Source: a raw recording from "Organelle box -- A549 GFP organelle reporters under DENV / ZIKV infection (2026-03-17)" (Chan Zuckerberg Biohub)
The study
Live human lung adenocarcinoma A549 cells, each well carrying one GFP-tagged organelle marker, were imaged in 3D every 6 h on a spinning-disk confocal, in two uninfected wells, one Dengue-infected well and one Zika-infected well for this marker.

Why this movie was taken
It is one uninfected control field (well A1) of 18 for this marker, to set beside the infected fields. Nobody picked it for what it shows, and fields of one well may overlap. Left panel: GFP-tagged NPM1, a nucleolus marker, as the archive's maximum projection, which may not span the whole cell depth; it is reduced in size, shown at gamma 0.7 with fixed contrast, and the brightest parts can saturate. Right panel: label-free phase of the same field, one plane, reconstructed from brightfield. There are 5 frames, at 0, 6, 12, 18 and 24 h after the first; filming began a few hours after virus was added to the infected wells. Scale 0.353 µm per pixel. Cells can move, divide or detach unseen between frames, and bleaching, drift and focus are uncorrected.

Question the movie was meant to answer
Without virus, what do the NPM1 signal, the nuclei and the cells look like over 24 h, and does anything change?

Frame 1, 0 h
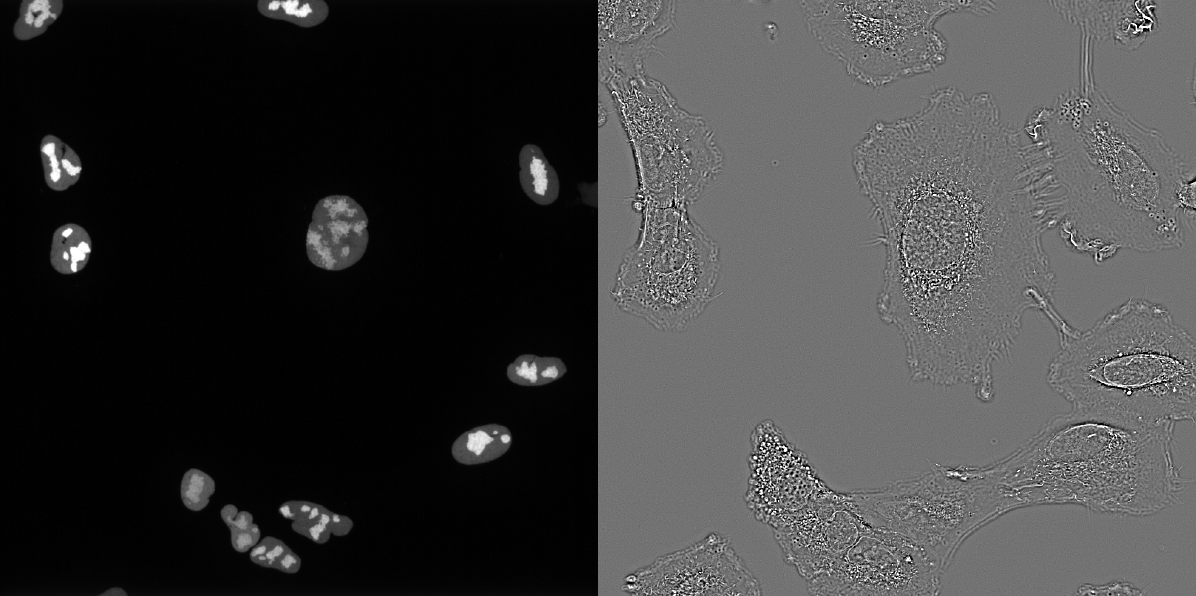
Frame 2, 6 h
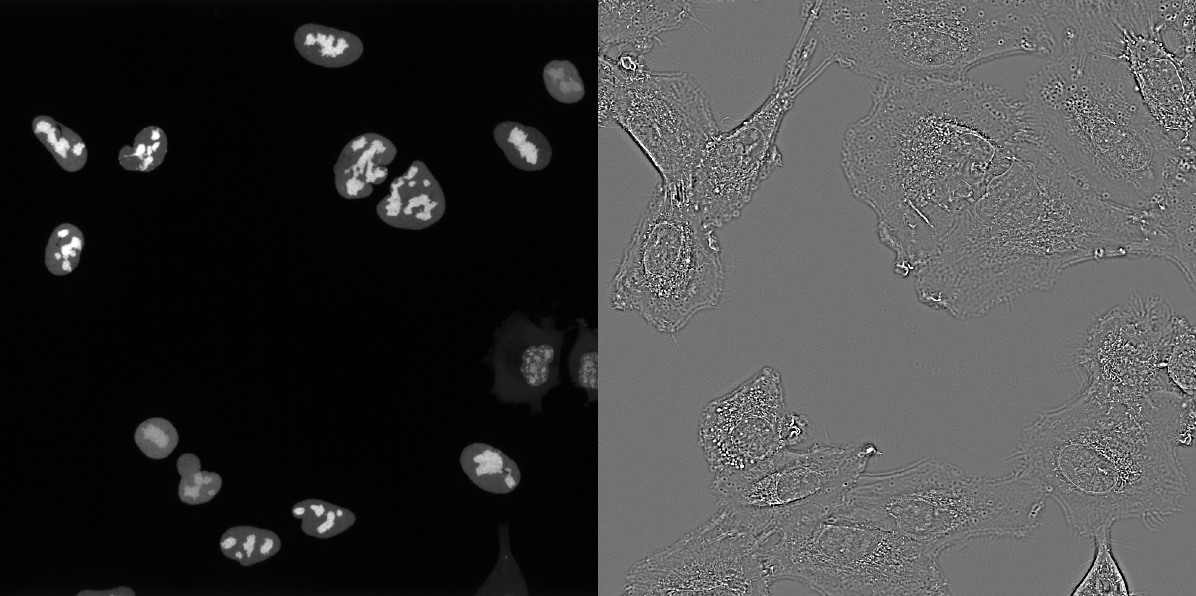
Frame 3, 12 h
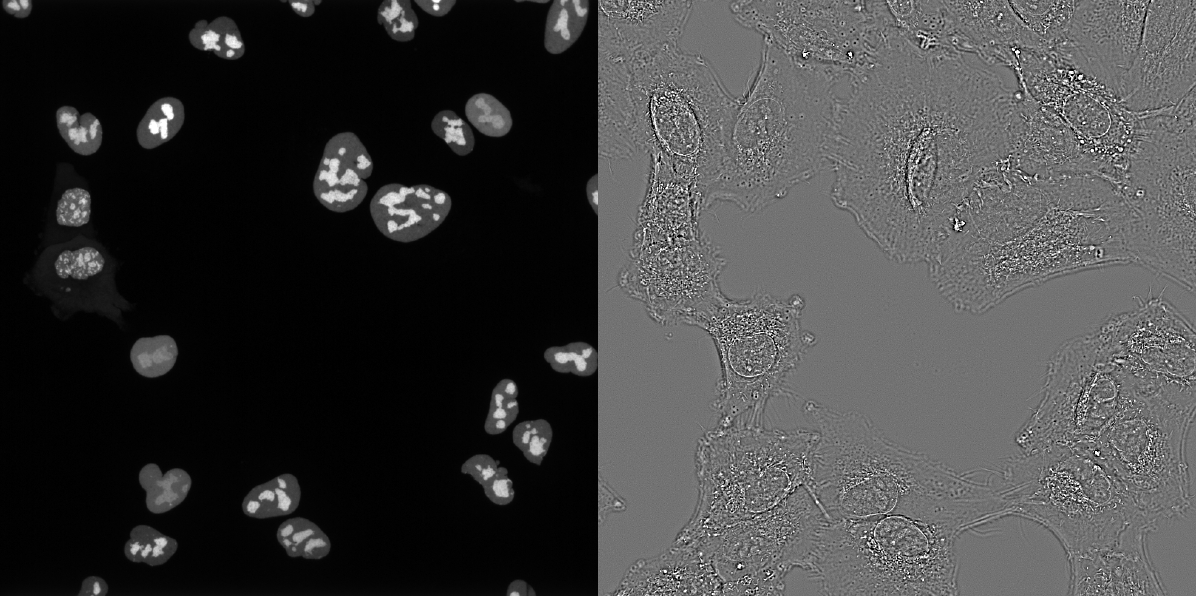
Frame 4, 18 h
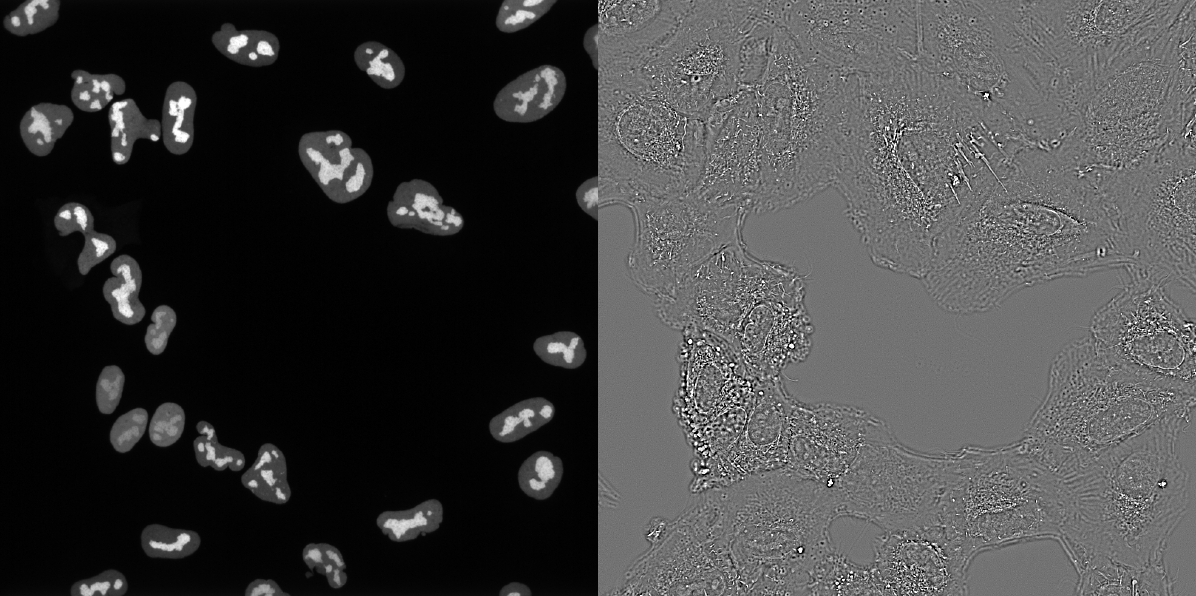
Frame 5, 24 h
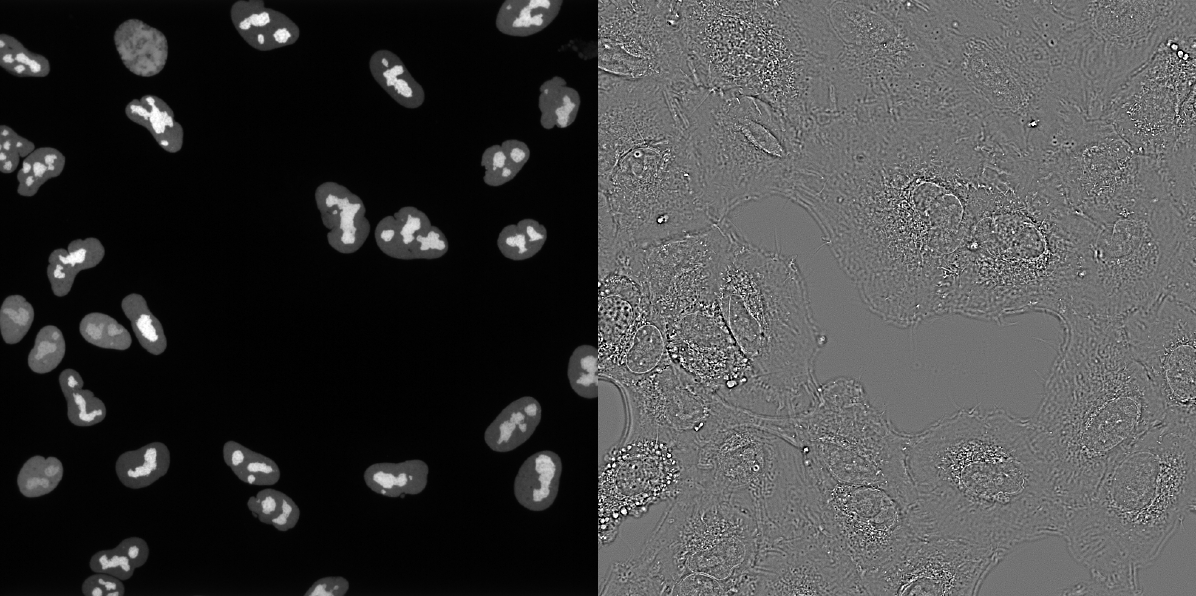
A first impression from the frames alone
Weak partitioning of NPM1 into nucleoli looks like a heritable cell state. Seen: a minority of nuclei have faint nucleoli in a nucleoplasm as bright as or brighter than their neighbours'. Two such nuclei at 12 h appear to become four smaller ones at 18 h, all with the same low contrast, and it neither recovers nor deepens by 24 h. Known: NPM1 normally disperses at mitosis and gathers again in nucleoli, as other pairs in this field do within about 6 h. Inference: a setting that survives complete nucleolar disassembly and rebuilding would have to lie in the cell rather than in one nucleolus, for example low rRNA synthesis, altered NPM1 modification or oligomerisation, or a clonal difference in tagged versus untagged NPM1. Low expression alone would not brighten the nucleoplasm.

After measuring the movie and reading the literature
Some nuclei hold less NPM1 in nucleoli
In about one in six nuclei of four uninfected fields a green nucleolar protein gathers only weakly in the nucleoli, and in one family a cell and what look like its two daughters and four granddaughters all showed the weak pattern; the cause is untested, but a mixed reporter cell line is the simplest explanation.

NPM1 normally gathers in nucleoli, disperses at mitosis and returns. The first reader saw a minority of nuclei where it gathers weakly and proposed that daughters inherit this. The weak class is real in the projected images; its inheritance rests mainly on one family, and its cause is untested. Dense lineage imaging, tag sequencing and total-NPM1 staining are needed and could not be run here.

In four uninfected fields 61 of 350 nucleus images are low, in three of the four. With display gamma removed, ratios in six movies form two groups near 1.7 and 4.6. Low nuclei have about half the nucleolar and 1.4 times the nucleoplasmic signal, so low expression alone does not explain them. In the main movie two low nuclei at 0, 6 and 12 h are followed by four smaller ones at 18 h, as the reader said. Divisions were not seen.

The stronger family is in uninfected2_5: one low nucleus at a gap edge, then two abutting in one cell outline, two apart at 12 and 18 h, and four at 24 h, 1.52-1.66 after 0 h. The links are inferred from 6 h frames. A normal mother at 2.3 gave daughters at 3.7-3.9 within 6 h, so this family stays low longer than recovery from mitosis takes.

Other measurements do not help. Linking blind to ratio kept only 7 of 14 low nuclei low in controls and 2 of 6 in virus wells; crowding causes swaps, but most links were not adjudicated. One low nucleus in the main movie is lost or changes. Low nuclei cluster in controls overall (30 of 71 against 14.6), not in uninfected1_5 or the virus wells, and repeated cells inflate the p value.

Could processing make this? Projection compresses ratios and may miss depth; stacks were not available. Equal edge sharpness and side-by-side classes make focus unlikely. Similar nucleolar area fractions are weak evidence because of the thresholding method.

I favour a mixed reporter line in which some families carry a tag version that enriches weakly. Imprecise integrations are common in tagged pools, and the nearest opened paper shows a shortened NPM1 isoform in nucleoplasm (PMC5707013). The record does not say how the line was made. A heritable cell state is still possible but less likely. I found no report of such a mixed NPM1 line in ten searches. The practical point is a caution: in this reporter, nucleoplasmic NPM1 occurs without virus, so infected wells need this baseline.

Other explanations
1. Faithful report of a lasting difference in the cell's own NPM1 biology (modification, oligomerisation, epigenetic or genetic): about 20%. For: the 1 family through two divisions. Against: needs more assumptions; images cannot separate it from the leading account.
2. Changed tagged/untagged balance with normal protein: about 8%. For: projected total 0.71 of normal. Against: nucleoplasm 1.44 times brighter.
3. Nucleolar stress or low rRNA synthesis: about 5%. For: stress moves NPM1 to nucleoplasm (PMC5133708, abstract). Against: continued division in the family, irregular nucleoli by eye, mixed healthy neighbours. rRNA synthesis was not measured.
4. Cell-cycle stage as main cause: about 5%. For: explains some low nuclei, and the 0 h mother (1.35) may be near mitosis. Against: family stays low at 12 and 18 h, when normal pairs have recovered.
5. Projection, focus or depth: about 5%. The archive projection may miss part of the depth and could lower nucleolar signal; no stacks were available to exclude this. Against: equal edge sharpness (0.253 v 0.252), classes side by side.
6. Main-movie four arrived independently: about 15%, for that family only.
Other or mixed causes: remainder.

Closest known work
Nearest opened: PMC5707013 (passages). eGFP-NPM1 R2 isoform, lacking exons 11-12, is nucleoplasmic in HEK293 while wild type is nucleolar. Same: sequence can cost tagged NPM1 its nucleolar enrichment. Differs: transfection, no lineages. Left as new: a mixed population within one reporter line and one family keeping the pattern.
PMC12075812 (opened, passages): imprecise and asymmetric integrations in human CRISPR tagging, also after sorting. Differs: no NPM1 localisation in passages read.
PMC4786410 (opened, abstract and references matched): NPM1 enters nucleoli via R-motif proteins and rRNA; no inheritance.
PMC11037917 (opened): split-mNeonGreen tagging in iPSCs; no NPM1 or mislocalisation passage matched.
Abstract only: PMC5133708 (stress glutathionylation moves NPM1 to nucleoplasm), PMC13663732 (tyrosine phosphorylation disrupts NPM1 pentamers), PMC11098740 (pooled intron tagging).

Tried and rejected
Ratio-blind linking for stability: came out against a stable state as it stands (7 of 14 low links stayed low in controls at 25 px; 10 of 25 at 40 px; 2 of 6 and 4 of 11 in virus wells). Log-ratio correlation was 0.62 and 0.47 in controls, 0.25 and 0.31 in virus wells. The main-movie cases compared with images look like neighbour swaps; the rest were not adjudicated.
Objective pair test: controls 3 both-low, 1 mixed, 8 both-normal of 12; virus 1 mixed, 1 both-normal of 2. Two of the three both-low pairs are one family; sisterhood was not established for the pairs.
Nucleolar area fraction: treated as weak, since Otsu constrains it.
A second low family in uninfected2_5 (1.67-1.95) was considered; its links span up to about 100 px and I make no claim on it.
Phase nucleoli were viewed, not measured.

